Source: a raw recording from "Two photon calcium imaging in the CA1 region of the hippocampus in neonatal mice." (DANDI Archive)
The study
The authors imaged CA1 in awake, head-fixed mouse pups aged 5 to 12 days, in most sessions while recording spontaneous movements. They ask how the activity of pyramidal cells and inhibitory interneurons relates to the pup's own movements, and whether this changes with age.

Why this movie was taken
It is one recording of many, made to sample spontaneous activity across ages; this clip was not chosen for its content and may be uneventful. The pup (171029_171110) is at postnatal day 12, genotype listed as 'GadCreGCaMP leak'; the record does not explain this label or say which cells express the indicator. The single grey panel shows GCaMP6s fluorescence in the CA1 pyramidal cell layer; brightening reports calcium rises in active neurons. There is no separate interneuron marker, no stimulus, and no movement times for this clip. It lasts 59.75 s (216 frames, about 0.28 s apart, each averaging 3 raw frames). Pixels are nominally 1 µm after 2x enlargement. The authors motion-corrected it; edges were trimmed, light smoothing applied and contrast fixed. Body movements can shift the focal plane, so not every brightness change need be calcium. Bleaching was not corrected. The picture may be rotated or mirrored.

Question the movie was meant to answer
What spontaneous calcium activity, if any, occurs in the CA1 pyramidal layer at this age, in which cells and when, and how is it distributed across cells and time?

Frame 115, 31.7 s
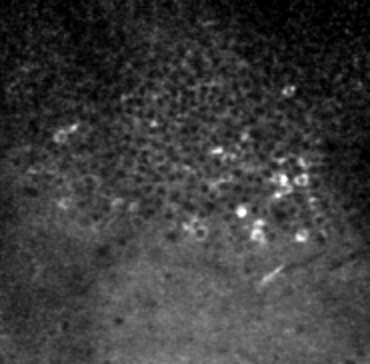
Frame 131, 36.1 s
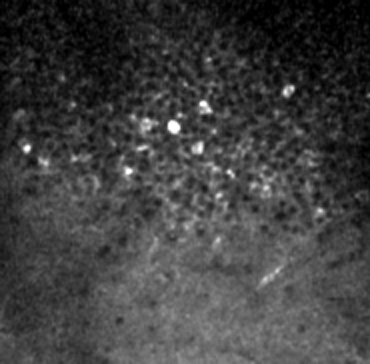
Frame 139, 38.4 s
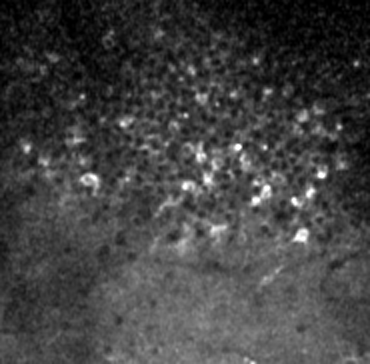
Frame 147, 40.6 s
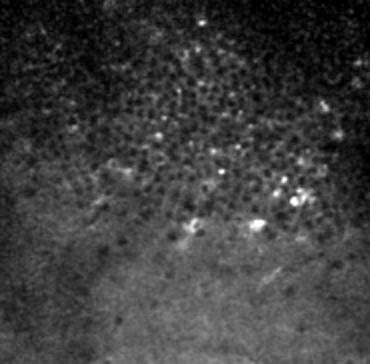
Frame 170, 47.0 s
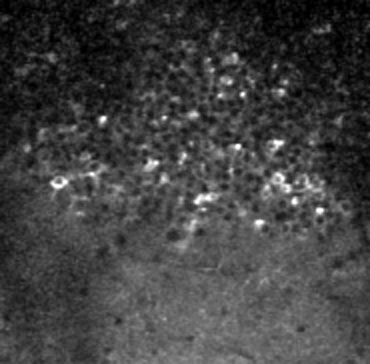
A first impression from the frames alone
The same sparse set of cells seems to return in two quiet periods about 24 s apart, before the next activity starts. Seen: between 25.6 and 30.6 s, as the layer is quiet or just restarting, the few bright cells include the elongated flank cell, the border ring, one compact soma, a round soma near the border and a deep ring. Between 51.1 and 54.5 s, just before the abrupt volley at 55.6 s, all five appear again at matching places (the round soma only faintly). Only about 1% of sources are lit in lulls, so this overlap looks larger than random draws would give; it was not tested. The notes treat these cells one by one and compare burst sets, not lull sets. Inference: CA1 at this age may have a small ensemble that fires during quiet periods or first escapes inhibition, beside a more randomly recruited burst population. Established: rare early-firing or highly connected cells have been described in developing hippocampus, but nothing here shows that these cells drive others.

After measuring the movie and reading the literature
A few hippocampal cells fire in the lulls
In one minute of recording from a 12-day-old mouse pup's hippocampus, only two of the five cells the first reader picked, plus one it missed, are brightest when most others are quiet; in two other pups of similar age such cells lit up at body movements, so they may be movement-driven inhibitory cells, but this clip cannot show that.

What cannot be tested comes first: this clip has no movement times and no interneuron marker, so cause and cell type are inferred. One test came out against the idea of a special opposed class: no movie has more population-opposed cells than independent shifting predicts (3 of 425 here below -0.25, 28 expected).

At postnatal day 12 most cells in this field rise and fall together (median raw correlation +0.37). The first reader thought five cells return in two lulls. There are five lulls, and only 2 of the 5 cells prefer them. The elongated flank cell is active in four lulls and spends 60% of its active time there, against 8% for all sources. The ring at the layer border glows through the two long lulls and weakly in a third. With an unlisted cell at (169,187), these are the only sources whose raw brightness clearly opposes the population (-0.34, -0.32, -0.27; next lowest -0.01). The compact soma is simply very active, the round soma enters at lull ends, and the deep ring follows the population. The five are not one ensemble.

The first reader's statistical hunch does hold in this clip: onset sets of different lulls overlap 2.9 times more than rates predict, against 0.77 in matched windows outside lulls (p=0.0025). Much of it rests on few cells: without the five and (169,187) the ratio is 1.0 or 1.45, significant at one of two thresholds. The same test passes in both other P11-12 pups (P11 on 5 shared onsets) and in none of three P7-8 pups; ratios shrink with a looser definition.

In the P12 pup with movement times, I chose opposed cells from frames away from movements. Twelve of 14 were then in the top 5% for mean brightening after movements; at P11, 2 of 2 at one startle. Responses varied: of the 8 originally defined cells, 8, 5 and 3 brightened at three movements, but only 0 to 3 at four falls without one. In one P7 pup none of 5 did at any twitch. The source paper reports the class-level version: after P9 pyramidal cells are inhibited after movement while interneurons are activated. I therefore favour movement-driven, probably inhibitory, cells at about 55%; uncoupled cells caught by chance remain a serious rival.

These cells do not appear to start the next volley: population onset rate has already fallen when the flank cell fires and stays low for three seconds, within the limits of 0.28 s averaging and a slow indicator.

What is left as new beyond PMC9363116 is only the lull-to-lull recurrence, from one minute per pup. PMC9762703 describes near-random burst recruitment at P11. I did not find a recurring lull set in pup CA1 in the papers read.

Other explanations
1. Uncoupled cells, rate and visibility (about 25%): a few cells independent of the network, or very active ones, seen more easily when neighbours are dark. For: no excess of opposed cells over independent shifts in any movie; only a few events per cell in one minute; best account of the compact cell. Against: lull overlap beats the rate-weighted null and matched windows in 3 of 3 P11-12 pups; raw traces of ring, flank and (169,187) are low in most bursts.
2. Release from inhibition, or a lull ensemble independent of movement (about 13%). For: flank onsets lag the population fall; ring stays on through long lulls. Against: in the P12 movie few anti-phase cells brighten at falls without a marked movement (3, 1, 0, 2 of 8).
3. Burst-initiating or hub cells (about 3%). Against: population onset rate stays low for 3 s after flank onsets (3.2, 1.9, 4.1 per frame vs 6.0 overall). Round and deep cells simply join the restart.
4. Focus, projection or processing artefact (about 4%). One plane, no projection. Averaging 3 raw frames (0.28 s) and slow GCaMP6s blur timing and lengthen burst tails, so the lag of flank onsets is approximate; onsets were used to avoid tails. Averaging cannot move a cell's brightness into a lull. Surround subtraction did create two false anti-phase sources, hence the raw criterion. The one-minute excerpt gives only five lulls and could have favoured this set by chance. Z-shift cannot be fully excluded, although neighbours follow other time courses and dark-nucleus rings recur at the same place.

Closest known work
Nearest, PMC9363116 (opened): same dataset and ages; movement-activated interneurons versus movement-inhibited pyramidal cells after P9. Left as new: only that some of the same cells return from lull to lull (overlap test); no new class or mechanism.
PMC9762703 (opened in part): CA1 in vivo; at P11 bursts recruit pyramidal cells almost at random, motifs few, population coupling peaks. Same: mostly positive coupling. Differs: pyramidal cells, mostly under nitrous oxide; no lull set in the passages read.
PMC7486410 (opened in part): early-born CA1 GABA hub cells, in adults activated by locomotion and correlated with synchronous events. Differs: coupled to, not opposed to, population events.
PMC11934222 (opened in part): rat frontal cortex; a minority of neuron pairs anticorrelated in nonREM, not due to DOWN-state firing. Differs in region, age and timescale.
PMC9662703 (Valero et al. 2021, sleep down-state-active ID2/Nkx2.1 neocortical interneurons): seen in a reference list; NOT available to open. Same idea, neocortex in sleep.
PMC6509281 and PMC11501041: search abstracts only (cortical PV cells in down states; adult CA1 interneuron networks).

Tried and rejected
- First automatic source matching put 'compact' and 'ring' on neighbouring sources; redone with hand-centred masks.
- Active-frame overlap is inflated by burst tails, so onsets were used.
- Subtracted negative correlations at the layer border were partly artefact; raw correlation also required.
- Startle ranking on the full trace was partly circular; repeated with anti-phase cells defined outside movement windows.
- Count of opposed cells against independent shifts: came out against an excess in all six movies.
- Row-band jitter as movement proxy: inconclusive and not checked on a movie with known movements.
- Ring onsets at low population onset rate: not significant (3 onsets, p=0.19). Flank (8 onsets) and (169,187) (9 onsets): below every circular shift.
- Source (128,59) beside the flank cell (r=0.50) removed as possible duplicate in exclusion tests.
- Not runnable: movement times or interneuron label for this clip; another recording of this pup.

